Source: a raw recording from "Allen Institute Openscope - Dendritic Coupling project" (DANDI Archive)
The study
The authors image awake, head-fixed mice, free to run on a wheel, that were habituated to Gabor-patch sequences and natural movies whose patterns were violated in later sessions. They ask whether coupling between apical dendrites and cell bodies depends on how well visual input matches predictions.

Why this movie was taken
It is one excerpt of many recordings, not chosen for what it shows. Female mouse 621603 (Rbp4-Cre;Camk2a-tTA;Ai93, 171 days old), primary visual cortex; two-photon GCaMP6f in layer 5 pyramidal neurons, brighter when calcium rises with activity. Two planes were recorded simultaneously: left, nominal 35 µm, aimed at apical dendrites; right, nominal 350 µm, aimed at cell bodies. Bright cells can ghost at the same spot in the other panel (crosstalk). Contrast is fixed but separate, spanning a much narrower intensity range on the left. Gabor sequences run throughout (four 0.3 s images, 0.3 s blank, every 1.5 s); surprise sequences 7.8-13.5 and 33.3-36.0 s. Mean running speed is about 0 until 24 s, then intermittent, up to 22 cm/s. Motion-corrected and denoised by the authors; 3 raw frames averaged, about 0.28 s per frame, 44.4 s in all. Scale not recorded; orientation may be rotated or mirrored.

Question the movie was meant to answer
How does activity in each plane vary over time, and does it change with surprise sequences or running?

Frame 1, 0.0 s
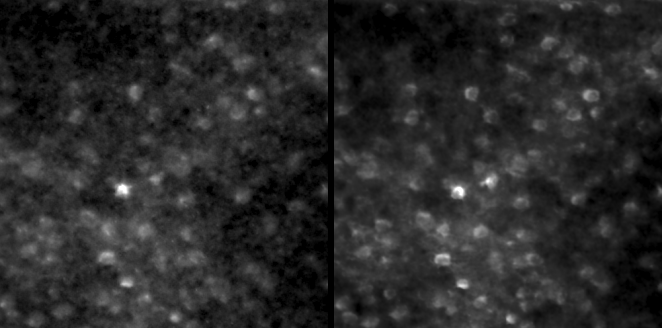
Layer 5 pyramidal neurons, the main output cells of visual cortex, span the cortical depth: their cell bodies lie deep, while each sends an apical dendrite up to a tuft near the surface. From other work, basal dendrites near the soma receive much of the feedforward drive, while the tuft receives feedback from higher areas. Dendritic calcium spikes can link the two compartments, and the experiment asks whether that coupling shifts when an image sequence violates expectation.

In the somatic plane, dozens of neurons appear as rings, because GCaMP6f fills the cytoplasm and is largely kept out of the nucleus. Most are dim, and a few are much brighter, one of them nearly filled in. That is consistent with sparse firing while the mouse sits still during familiar Gabor sequences, but a single frame cannot separate raised calcium from strong indicator expression; only brightening and decay will.

The nominal dendritic plane mostly repeats these cells as blurred, soma-sized spots at matching places, including the brightest one, so they are probably crosstalk rather than tufts. Even the short oblique process there has a counterpart in the somatic plane. Tuft activity will therefore be credible only where signal appears in the superficial plane without a somatic partner at the same spot.

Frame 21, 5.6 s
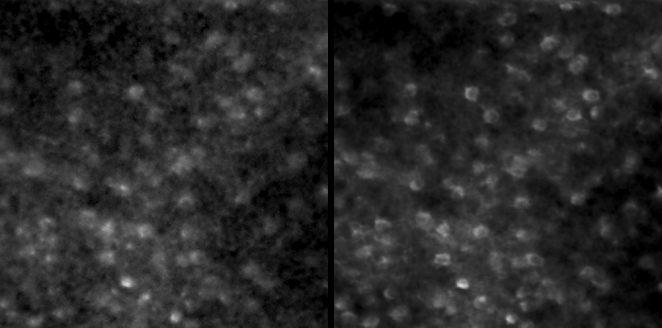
Individual layer 5 neurons are firing in brief, scattered episodes while the mouse sits still and the Gabor sequences remain familiar. The brightest cell at the start loses most of its signal by 0.8 s and then fades more slowly to a dim ring, while its bright neighbour is already dim by 0.8 s, so both had raised calcium. Around 2.0 s two other cells light up, one of them barely detectable at rest, and both fall back by 2.8 s. Such transients probably reflect short bursts, with calcium pumped out and GCaMP6f releasing it within a second or so. A cell low in the field stays bright throughout, which suggests strong expression or sustained calcium.

Spots in the superficial plane brighten and dim with these somata at the same positions, strengthening the crosstalk reading. No clear tuft event stands apart. Different cells take turns, as sparse or stimulus-selective firing would produce, but these frames cannot assign them to particular images.

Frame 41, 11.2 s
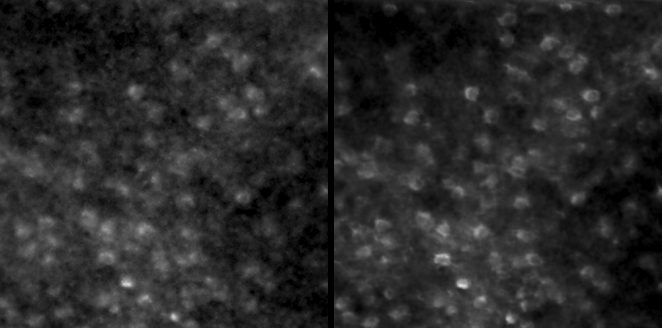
Layer 5 activity stays sparse as the first surprise sequences begin at 7.8 s: flares are no more frequent than before, and the mouse is still stationary. A dim soma near the field's edge, one of the pair that flared at 2.0 s, fires again more weakly at 6.4 s and is back to baseline by 7.5 s, before the surprise. On the opposite edge another dim soma flares briefly at 8.7 s, during the surprise, and a ring just above the persistently bright cell brightens modestly at 11.2 s. Single cells at single time points cannot be tied to the violation, and selective or opposing responses in a few cells could be missed.

The superficial plane does something the somata do not. Its whole background brightens very faintly from about 6 s, is highest around 8-9 s and is fading by 11 s, while the somatic background dips slightly, so this haze is not crosstalk. It starts more than a second before the surprise and resolves no branch or spot. Diffuse superficial neuropil is one possibility, stray light or slow optical change another. No discrete dendritic event is evident.

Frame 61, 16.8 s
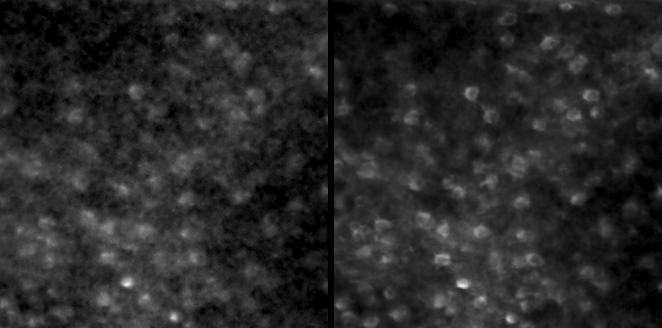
Individual layer 5 neurons keep firing in separate episodes, both late in the surprise block and after it ends at 13.5 s, with the mouse still. Two distant somata that were dim at 11.2 s flare strongly by 12.0 s. One is nearly back to baseline at 13.1 s, while the other, near the left edge, is still settling at 14.0 s, probably because its burst was larger or longer. A third cell brightens modestly at 13.1 s and is dim again by 14.0 s.

Strong events also occur once familiar sequences return. At 15.1 s a central soma flares sharply and decays within about half a second; it is the bright neighbour seen at the very start, so it has now fired twice, and an upper-left soma brightens with it. Another, beside the persistently bright cell, rises at 14.8 s, peaks at 15.9 s and has mostly decayed by 16.8 s. The paired flare at 12.0 s could reflect shared visual drive or coincidence; one occurrence cannot show a surprise response.

In the superficial plane the strong flares recur at matching positions, as crosstalk would, though the 15.1 s one is weak there. The faint superficial haze has faded by about 14 s, whether or not the sequences were surprising at that moment.

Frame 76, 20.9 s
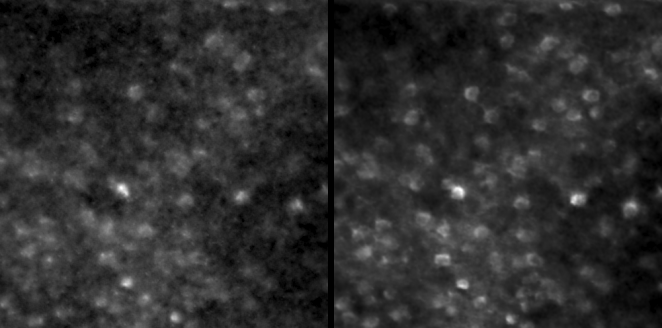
Layer 5 firing remains brief and scattered, but three well-separated neurons now raise their somatic calcium together. Two of them are active for a second time or more. The one near the field's edge brightened at 18.2 s, had largely faded by 19.0 s and flares again at 20.9 s; the left-central one is the brightest cell of the opening frame and also rose a little at 17.6 s. Between those episodes, a different soma in the upper cluster rises slightly at 19.0 s, peaks at 19.6 s and is nearly at baseline by 20.1 s, as a short burst would produce.

The mouse is still and the sequences are familiar, so coincident flares like the pair at 12.0 s need neither surprise nor running. Shared visual drive, an internal fluctuation or chance could align them. That the same cells return suggests a minority of readily driven neurons carries much of the visible activity. The persistently bright cell has dimmed slightly, but it stays bright, so strong expression probably accounts for most of its signal.

Each flare has a superficial counterpart at the same spot, though weak for the 19.6 s cell, so crosstalk still explains them better than independent tuft activity.

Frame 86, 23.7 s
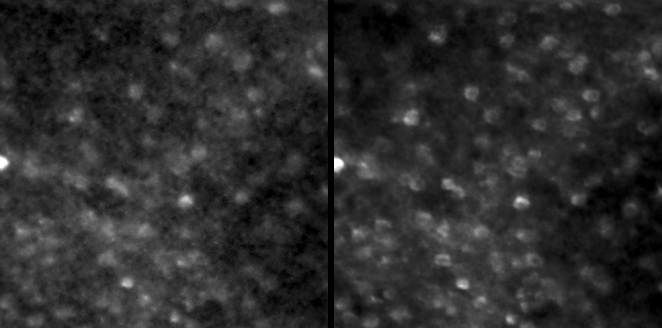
Layer 5 neurons keep taking turns, but several somata now become active close together. The three that flared at 20.9 s decay at different rates: one falls sharply by 21.5 s, while the other two take until about 22.3 s, probably because their bursts were larger or longer. A lower-left soma, one of the pair that flared at 12.0 s, and one at the top edge brighten at 21.5 s; another flares only around 22.3 s, and a central soma rises by 22.9 s and remains active. The immediate neighbour of one earlier responder brightens at 23.2 s, so adjacent cells fire separately.

At 23.7 s an edge neuron lights up intensely, together with a previously almost invisible soma and a modest rise in a third. Running begins around 24 s, so arousal or preparation to move could contribute, but visual drive or chance would also fit.

The edge flare has a matching superficial spot, as crosstalk would. The lower-left flare has only a weak one and the 22.3 s flare none that is clear, so leakage is uneven. The top-edge cell's superficial spot keeps slowly brightening after its somatic flare has decayed. The diffuse superficial haze has also returned since about 18 s, before running and during familiar sequences, so that slow background change rather than a tuft spike may underlie the lingering spot.

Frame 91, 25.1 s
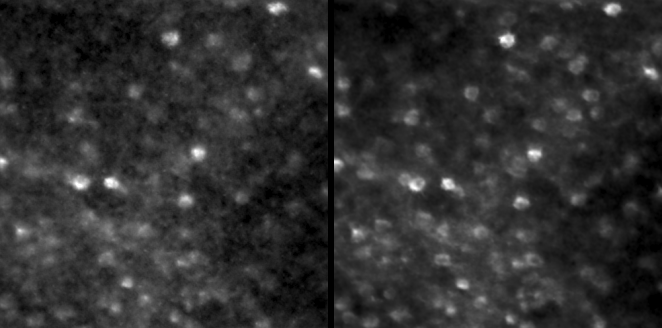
Layer 5 recruits more neurons as running begins around 24 s, in staggered bursts rather than one population-wide event. By 24.3 s a top-edge soma and a lower central one flare, and a side-edge neuron is rising toward its 24.6 s peak, joined by a bottom-edge cell. At 24.9 s a left-central cell fires, and by 25.1 s its near neighbour, an upper soma and another central soma are bright, with two dim edge cells rising slightly. Meanwhile the lower central flare has largely decayed, and the intense cell from 23.7 s is fading. Most other somata barely change.

In other studies running raises layer 5 activity in visual cortex (PMC6974354), and acetylcholine released during locomotion makes layer 5 cells more responsive to their inputs (PMC11281783), so arousal may be adding gain to selectively driven cells. Successive Gabor images could also set the stagger, and one running onset cannot separate these.

The strong flares have superficial counterparts of similar shape and timing, favouring crosstalk. The lower central cell's superficial spot seems to rise first, at 24.0 s, but its soma has started to rise by then too, and the lead is only about 0.1 s, less than one frame. That is too short to count as a tuft event leading its soma.

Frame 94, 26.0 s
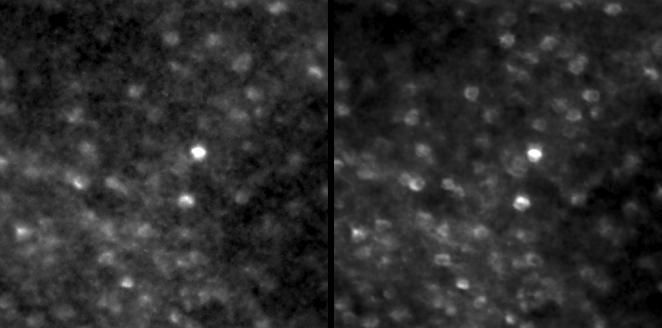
Two layer 5 neurons that were already brightening now fire much more strongly, while many of the cells recruited around running onset fall quiet. One is the left-central neighbour that had joined at 25.1 s, the other the central soma above the steadily active one; both peak by 25.4 s, their dim nuclei masked by the intense surrounding signal. The left-central one then drops quickly and is a ring again by 26.0 s, whereas the central cell remains intense, probably because its burst lasted longer. The left-central cell that fired first, at 24.9 s, has lost most of its signal by 25.4 s, and the upper and top-edge somata are also well down. A left-edge soma flares at 25.4 s, a faint upper cell rises briefly at 25.7 s, and the soma below the central cell brightens modestly by 26.0 s.

Each cell's burst around running onset was therefore brief, and activity continued by passing to other neurons rather than by the same ones staying on. An arousal boost or changing Gabor drive could explain this, and intermittent running prevents a firm link.

The two strong flares follow the same course at matching superficial spots, supporting crosstalk; the 25.7 s flare has no clear counterpart there.

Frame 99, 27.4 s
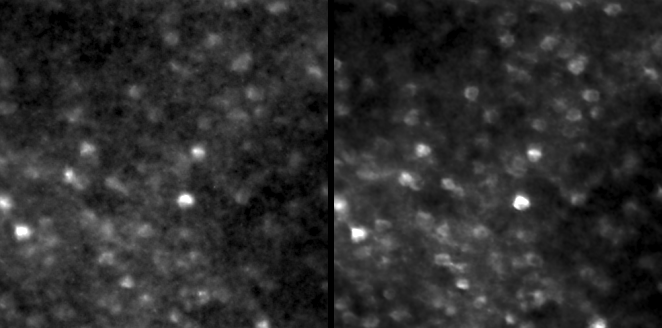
Layer 5 activity picks up again after the brief lull, with neurons firing in two loose groups about half a second apart. A soma low in the field starts to rise at 26.5 s and peaks at 26.8 s, when an upper soma and a mid-left one also flare; all three decline by 27.1 s. The second group then brightens: the left-central pair's upper member, the soma above it, a bottom-edge cell and two near the left edge. The soma below the central cell, which had dimmed after 26.0 s, fires again intensely at 27.4 s, while the central cell fades slowly.

Groups tuned to different Gabor images could produce this stagger, but one cycle cannot show stimulus locking, and intermittent running may add gain. A fuzzy patch near the lower left brightens around 26.5 s without a ring, probably an out-of-focus cell or neuropil.

The strongest flares have matching superficial spots, while the upper and mid-left ones have only weak counterparts, again favouring uneven crosstalk over tuft activity.

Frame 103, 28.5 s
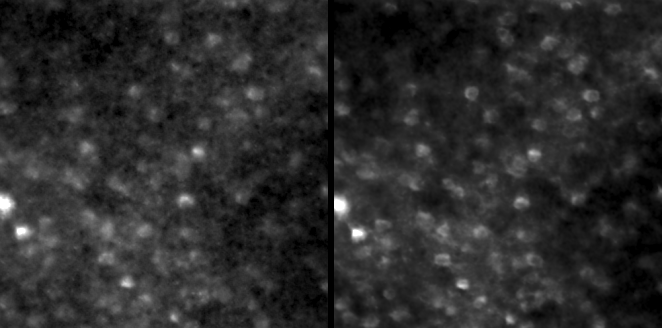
Most of the second group of layer 5 neurons now stops firing and clears its calcium, while one cell at the left edge keeps building. That neuron is moderate at 27.4 s, becomes intense by 27.9 s and is still very bright at 28.5 s, so it probably fired a longer burst. Its near neighbour stays bright and declines only slightly. The left-central pair's upper member has faded by 27.9 s, as has the bottom-edge cell, whereas the soma above the pair declines more gradually. The intense soma below the central cell drops steeply between 27.7 and 28.2 s and is a ring again, consistent with its burst having ended. An upper soma brightens modestly at 27.7 s and then dims.

This second recruitment was therefore also transient, with cell-specific durations rather than a sustained rise in activity. Both visual drive and intermittent running remain possible causes.

The left-edge rise and the central and bottom-edge decays are mirrored in the superficial plane, again favouring crosstalk; no independent tuft event appears.

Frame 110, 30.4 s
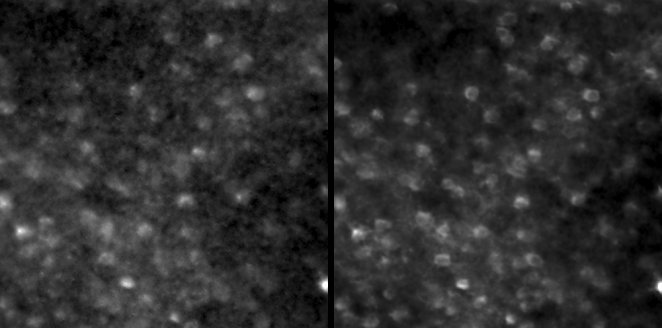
Layer 5 activity subsides as the last strong responders of the second group clear their calcium and running slows to about 1 cm/s on average. The left-edge neuron, still intense at 28.8 s, drops markedly by 29.0 s and then fades more slowly to a dim blur by 30.4 s. Its near neighbour loses most of its excess signal by 29.0-29.6 s but stays moderately bright. Most other somata barely change, so these recruited cells did not stay on.

New activity comes from separate cells. A small, previously inconspicuous soma in the upper left appears around 29.6 s and stays visible to 30.4 s, joined by a faint rise in a cell just below it. A lower right-edge neuron starts to brighten by 30.2 s and is intense at 30.4 s, probably a strong burst. The sequences are still familiar and the mouse is almost still, so this burst needs neither surprise nor fast running; visual drive remains possible.

The left-edge decay and right-edge flare are matched in the superficial plane, whereas the small soma has no clear counterpart, again fitting uneven crosstalk.

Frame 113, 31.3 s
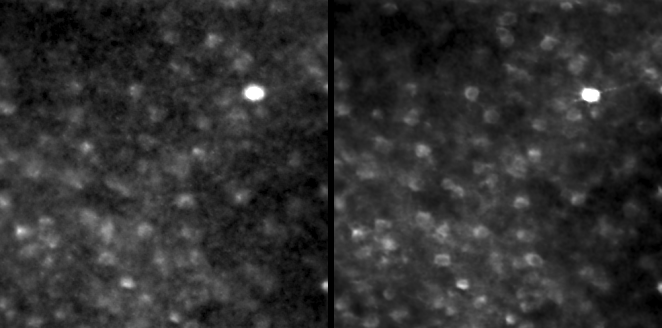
One layer 5 neuron in the upper right fires an exceptionally strong burst while the sequences are still familiar, before the next surprise at 33.3 s. Its soma is a moderate ring until 30.7 s, jumps by 31.0 s and is saturated by 31.3 s, with its nucleus masked. Thin, partly beaded processes also brighten close to the soma on both sides. They lie in the somatic plane, so they are probably basal dendrites or axon carrying spike-evoked calcium, not apical tuft. A faint line continues toward the field edge, but it is already visible before the burst and hardly changes, so calcium is seen to rise only in the nearest stretch.

Elsewhere firing stays sparse: a left-central soma and one in the lower left brighten by 31.0 s, as does a cell at the right edge level with the burster. The lower right-edge neuron has lost much of its signal by 31.0 s, and the small upper-left soma has faded by 31.3 s.

The burst appears in the superficial plane as a soma-sized spot with the same timing, strong support for crosstalk. Visual drive or the start of a new bout of running could contribute, but neither would explain why this cell alone responds so strongly.

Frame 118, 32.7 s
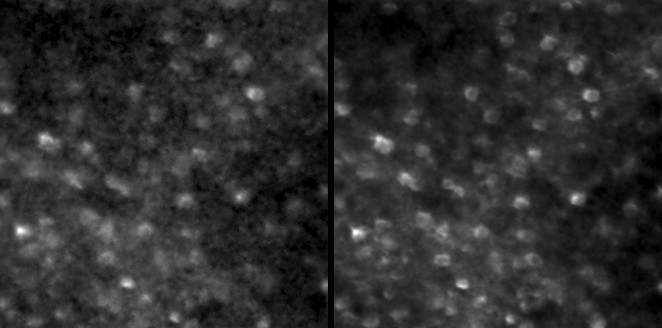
The exceptional burst has ended, and firing passes to a series of other layer 5 neurons as running picks up to a mean of about 14 cm/s. The burster falls steeply from saturation at 31.3 s to a bright ring with a visible nucleus by 31.8-32.1 s, then declines slowly, as calcium is cleared and GCaMP6f releases it. Its right-hand process has lost most of its added signal by 31.6 s and nearly all by 31.8 s, while the soma stays bright, probably because thin processes clear calcium faster and start with less signal.

A left-edge soma then peaks at 31.8 s and dims. The lower-left cell that flared at 12.0 s and was also bright at 28 s becomes intense again by 32.1 s, and a mid-left and an upper-right soma rise at 32.4 s. At 32.7 s a previously faint left-side soma flares and a right-side one brightens. This stagger is close to the 0.3 s image duration, so selectivity for successive Gabors is possible, but one pass cannot show it, and running may add gain. All of this precedes the surprise at 33.3 s.

Most flares have matching superficial spots, though the upper-right cell's is weak, again favouring uneven crosstalk.

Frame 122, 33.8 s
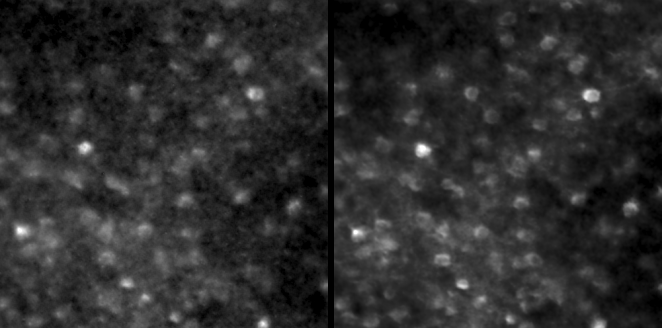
Layer 5 activity passes to a new set of neurons as the surprise sequences begin at 33.3 s, still without shared brightening across the population. The mouse is now in its fastest running so far, averaging 22 cm/s over the bin that starts at the same moment, so surprise and running cannot be separated here. The left-side soma that flared at 32.7 s stays intense to 33.0 s, then drops sharply by 33.2 s as its burst ends; the right-side cell fades too. By 33.2 s a soma near the right edge and one at the bottom edge have brightened, too early to be clearly surprise-driven. A left-central soma rises slightly at 33.2 s, more at 33.5 s, and is intense with its nucleus masked at 33.8 s.

The upper-right burster brightens again by 33.8 s to under half its earlier peak. The faint line toward the field edge does not brighten with it, so this smaller burst loaded little detectable calcium there. All of these cells except the left-side pair's faint member had strong bursts earlier under familiar sequences, so violation is not required. The left-central timing fits surprise, but that cell also flared at 15.1, 27.4 and 31.0 s, and changing Gabor drive or running could equally explain it.

The left-central and two edge flares have matching superficial spots, again favouring crosstalk.

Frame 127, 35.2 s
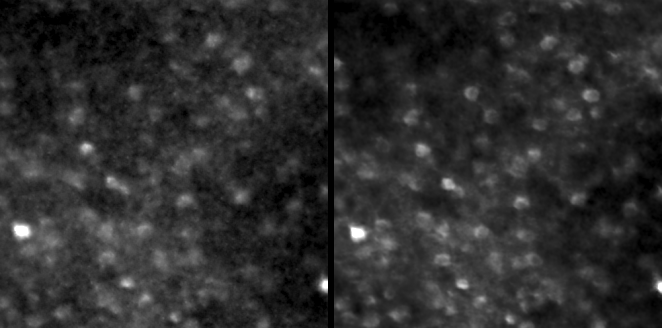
Layer 5 firing moves quickly through different neurons during the surprise block, with more cells flaring per second than at any time while the mouse sat still, yet no population-wide brightening. The left-central soma's burst drops by 34.1 s, rebounds partly at 34.6 s and is moderate thereafter, and the upper-right burster fades.

A second left-central soma and a fuzzy lower-left patch rise together at 34.1 s and peak at 34.4 s, when an upper-right soma and one low in the field brighten more modestly. The patch then subsides, while the left-central soma dims and partly recovers at 34.9 s, suggesting a second, smaller bout of spiking; a lower-left edge soma flares at 34.6 s. Two edge neurons take over: both are rising by 34.6 s, and the left one is very intense at 35.2 s, probably from sustained spiking. Neither needs surprise. The lower right-edge one burst at 30.4 s, and the left one flared at 12.0 s, around 28 s and at 32.1 s.

The half-second stagger could follow successive Gabors. Violation could be adding gain, but the mouse is also running at its fastest, and the burst of activity near 24-25 s arose with running and no surprise. Superficial spots match the strongest flares, again favouring crosstalk.

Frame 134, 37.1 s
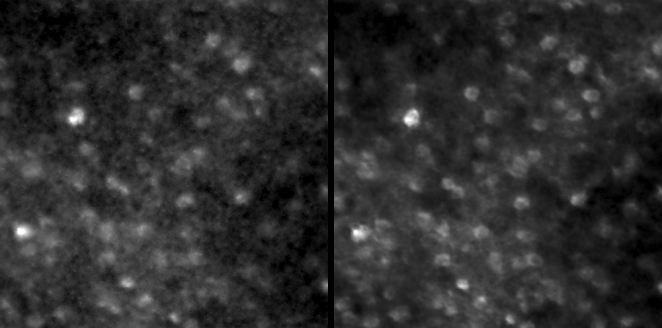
Layer 5 firing keeps moving between single neurons as the surprise block ends at 36.0 s, and neither plane shows a shared change at that boundary. Running has slowed to about 2 cm/s on average by now. The left-edge neuron stays intense to 35.8 s and then declines slowly, still bright at 37.1 s, so its spiking was probably prolonged. The lower right-edge cell dims over the same period, and two left-central somata return to dim rings, one by 35.5 s and the other more gradually.

A right-central soma flares at 35.8 s, late in the block, and has lost most of its signal by 36.3 s, as a short burst would produce. It is one of the three cells that fired together at 20.9 s under familiar sequences, so its burst is not specific to surprise. By then a diffuse central cell and one near the top edge have brightened, and both soon subside. An upper-left soma rises at 36.9 s and is intense at 37.1 s, after familiar sequences resume, so strong bursts again need no concurrent violation. Gabor selectivity and the slackening running remain possible influences.

The 35.8 and 37.1 s bursts have matching superficial spots, whereas the top-edge flare has no clear one, again fitting uneven crosstalk.

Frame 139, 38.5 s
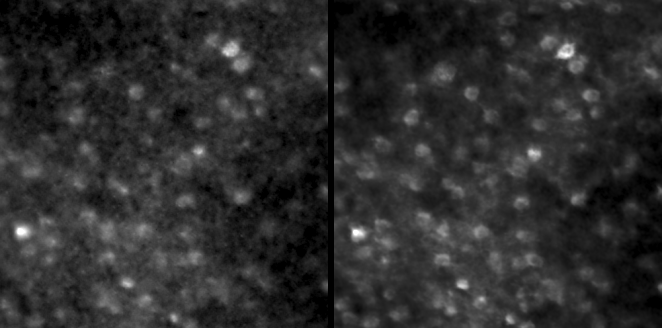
Layer 5 firing hands over to another set of neurons after familiar sequences resume, with no population-wide change. The upper-left soma's burst ends quickly: it is still bright at 37.4 s but a moderate ring by 37.7 s. A bottom soma flares at 37.4 s and fades by about 38.0 s. Three well-separated cells then brighten together by 38.3 s and further by 38.5 s: an upper-right soma, barely visible before between two steadier neighbours, a central one, and a broad, fuzzy upper-left one that probably lies partly out of focus. Shared Gabor drive, intermittent running or chance could align them; concurrent surprise is not needed.

The left-edge neuron's decline has stopped. It regains intensity by 37.7 s and stays very bright, which suggests renewed spiking, because GCaMP6f would otherwise have kept fading.

The upper-right and central flares have matching superficial spots, whereas the fuzzy cell leaves only faint haze there, again favouring uneven crosstalk over tuft activity.

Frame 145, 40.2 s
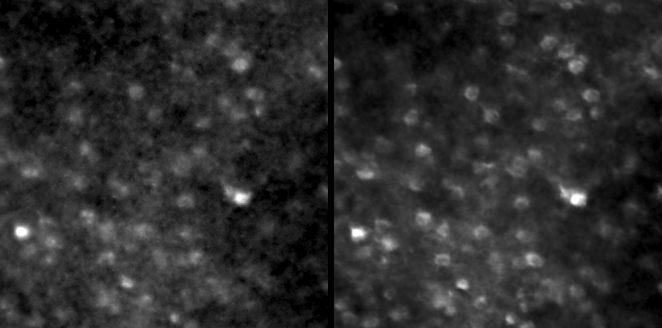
Layer 5 firing passes rapidly between cells, ending with a strong burst that lights a stout process beside a neuron. This right-side soma is a dim ring until 39.9 s and is intense with its nucleus masked at 40.2 s. It is the cell that also fired at 20.9 and 35.8 s. A stout process toward the field centre lights up with it, probably a proximal dendrite filled by spike-driven calcium entry. The same process barely brightened at 35.8 s, when the soma was also masked, so either this burst is larger or longer, or an overlapping neighbour has joined in.

Before that, the upper-right trio's middle cell dims by 38.8 s and its lower neighbour peaks at 39.1 s, staying active to 39.9 s, when the middle cell briefly brightens again. A left-side soma and a lower central one flare together at 38.8 s and fade, followed by an upper left-edge cell and a second left-side soma around 39.7 s. The persistently active left-edge neuron stays bright, implying ongoing spiking. Familiar Gabors or running, which averages about 19 cm/s until 40 s, could drive these handovers.

The superficial plane repeats both the burst and its process at once, favouring crosstalk over tuft activity; the 38.8 s left-side flare has little counterpart there.

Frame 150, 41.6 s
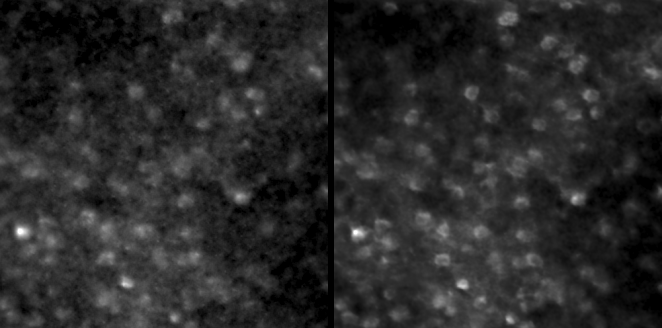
Layer 5 quiets as several neurons clear calcium together, leaving only scattered new firing. The right-side soma and its stout process stay intense to 40.5 s, then drop sharply by 40.8 s and more slowly to 41.6 s, as expected once the burst ends. The process dims faster than the soma, much like the earlier upper-right burster's processes, probably because it has more surface per volume for calcium extrusion. Two left-side somata and the lower central one also settle to dim rings. The left-edge neuron weakens by 41.6 s, so its sustained spiking may be easing.

New activity is brief: a fuzzy low patch brightens at 40.5 s, and a cell toward the upper left edge is active at 40.5–40.8 s. A top-edge soma flares at 40.8 s and fades by 41.3 s, just before the ring directly below it brightens at 41.6 s. Adjacent cells thus fire in succession under familiar Gabors, with no need for a concurrent surprise.

The burster's decay and the top-edge flares are matched in the superficial plane, consistent with crosstalk.

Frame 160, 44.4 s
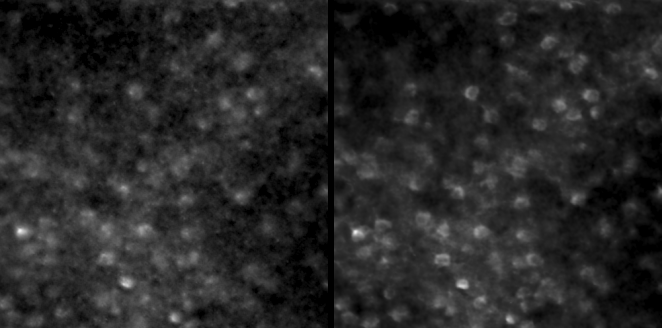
Layer 5 ends the recording much as it began, with scattered neurons bursting in turn while most of the population stays quiet and the mouse has stopped running. The left-edge neuron fades to 42.5 s, rebounds to an intense peak at 43.0-43.6 s and declines again by 44.4 s, so its easing was a pause between bouts of spiking. The top-edge ring drops by 42.2 s, when a right-side soma, the edge cell of 18.2 and 20.9 s, and a blurred bottom-edge cell flare and then fade. An upper-left corner soma is active at 43.0 s and fading by 43.6 s. One member of the right-hand cluster brightens at 43.0 s and again at 44.4 s.

The bottom-edge, left-edge and corner events have superficial counterparts, but the right-side flare has no clear one, as uneven crosstalk predicts. Across the movie, activity turns over with no effect of surprise while the mouse is still. Bursts become roughly three times more frequent from about 24 to 42 s, the period containing the running, and subside as it ends. The second surprise falls inside that period, so its own effect cannot be isolated. Tuft-soma coupling cannot be judged because no convincing independent tuft event emerged.

